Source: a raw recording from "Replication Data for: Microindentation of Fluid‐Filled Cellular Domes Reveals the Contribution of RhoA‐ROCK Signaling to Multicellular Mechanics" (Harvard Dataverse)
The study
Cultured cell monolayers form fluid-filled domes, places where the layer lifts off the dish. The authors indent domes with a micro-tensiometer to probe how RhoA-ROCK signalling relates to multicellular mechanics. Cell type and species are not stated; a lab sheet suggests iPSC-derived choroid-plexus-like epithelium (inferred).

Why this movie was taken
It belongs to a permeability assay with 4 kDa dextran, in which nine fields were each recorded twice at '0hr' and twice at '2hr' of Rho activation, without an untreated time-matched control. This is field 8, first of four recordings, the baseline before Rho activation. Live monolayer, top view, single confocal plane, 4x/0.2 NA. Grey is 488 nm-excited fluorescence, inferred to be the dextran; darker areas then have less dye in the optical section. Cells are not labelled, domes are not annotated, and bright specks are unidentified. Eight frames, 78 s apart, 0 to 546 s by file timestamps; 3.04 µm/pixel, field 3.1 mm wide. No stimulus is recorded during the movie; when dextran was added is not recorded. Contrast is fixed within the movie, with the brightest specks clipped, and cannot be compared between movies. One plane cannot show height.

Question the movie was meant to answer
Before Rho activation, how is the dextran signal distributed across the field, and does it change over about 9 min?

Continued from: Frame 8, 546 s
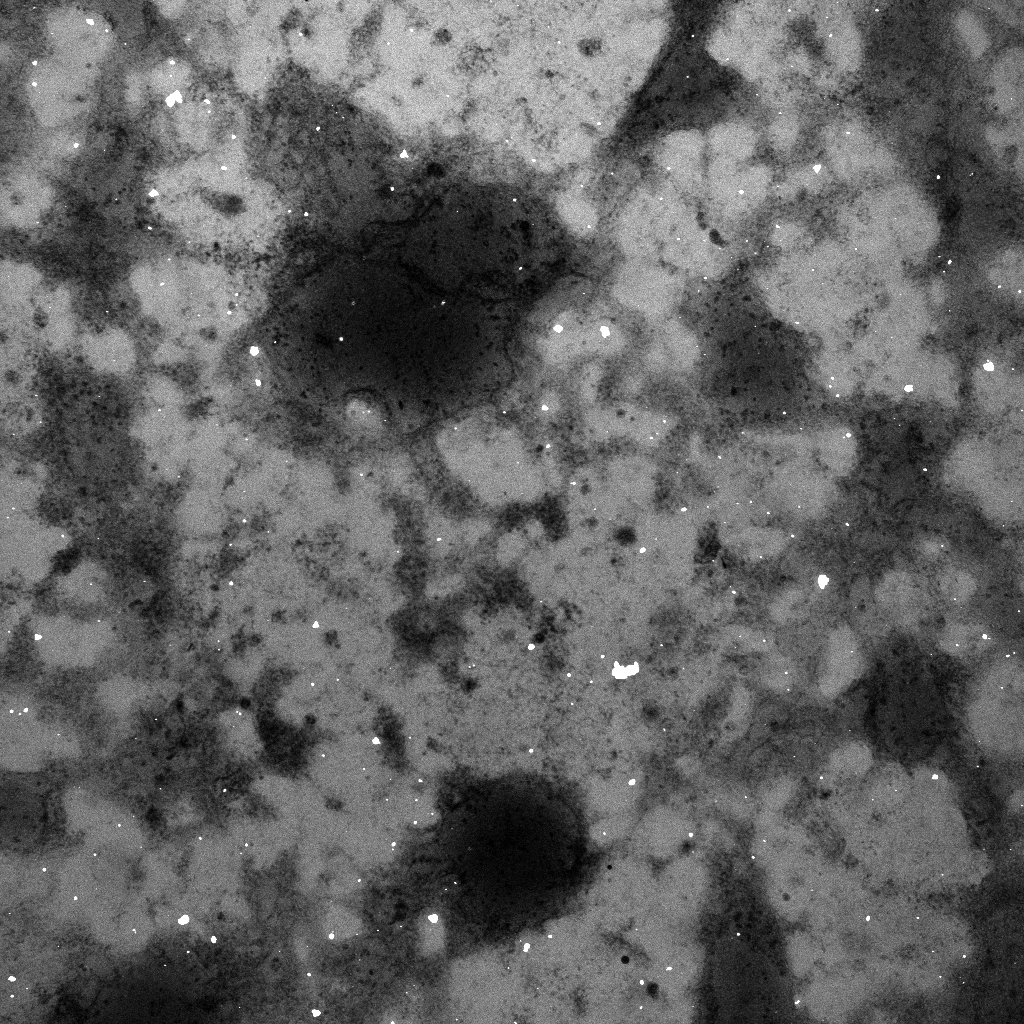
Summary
The living epithelial sheet kept an uneven but stable pattern of 4 kDa dextran throughout its 9.1 min baseline. In absorptive, dome-forming epithelia, ion transport draws water beneath the cells, tight junctions limit its escape, and the trapped fluid lifts the sheet. The two rounded, dye-poor regions here, about 0.5 and 0.9 mm across, would fit such domes. Thick tissue displacing dye could look the same. Native choroid plexus secretes the other way, through apical Na+ pumps (PMC5508927), so if these cells are of that type, how they would fill a dome from below is unexplained.

From 0 to 546 s both regions kept their outlines, dark interiors and inward gradients, and the dye-rich patches between the darker bands stayed in place. Free dextran should diffuse about 0.4 mm in that time, so tissue probably holds the pattern. The medium, in contrast, kept moving. A large bright aggregate travelled past the smaller region, at about 3 µm/s at its fastest, slowed after 234 s, turned repeatedly, and by 546 s had drifted back sideways. No collapse, tearing or large contraction of the sheet was visible.

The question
The movie answers the descriptive question clearly at this resolution. Dextran signal is high in broad, scalloped patches, lower in bands between them, and lowest in two rounded regions, with a third, similarly dark region cut by the field edge and smaller dark areas elsewhere. A gradual fall in brightness across the field recurs in other fields and is probably optical. The pattern does not change: outlines hold, and the area of each rounded region stays within about 3% once overall brightness is allowed for. The overall signal does creep up, by about 4–5% in the dye-rich patches, with its largest step by 156 s. The dome interiors gain least in absolute terms, and other baseline fields show a similar step, so this is probably drift or mixing rather than passage into the domes. The permeability question is answered only partly. Stability argues against gross, rapid leakage, but slow passage could be hidden by that drift, and the unknown time of dextran addition means the dye may already have reached steady state. One plane cannot separate a sealed dome from a mound, and nothing here tests the effect of Rho.

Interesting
1. Fine dark lines divide the larger dye-poor region into a darker lobe and a paler one throughout. They may be folds, or a seam between adjoining domes. In a recording of this field about three hours later, after Rho activator, sharp dark lines in the same place separate two rounded lobes, which favours a seam. Confidence in the lines is high, in the seam moderate. A z-stack with membrane and actin labels would test it.

2. Loose bodies drift at different speeds and sometimes in opposite directions. Thermal convection is likely, but if these are choroid-plexus-like cells, cilia could contribute: human stem-cell-derived choroid plexus cells beat motile cilia in younger cultures (PMC12134268). Confidence is high for uneven flow, low for its cause. Faster imaging of tracer beads, with cell-free wells and cilia inhibition as controls, would test it.

3. Specks within the larger region's outline shift by tens of micrometres between frames, so some fluid probably lies in that section. They could be debris trapped beneath the sheet or particles passing above it; confidence in either is low. Z-stacks locating specks relative to labelled cells, with beads added only to the medium, would tell.

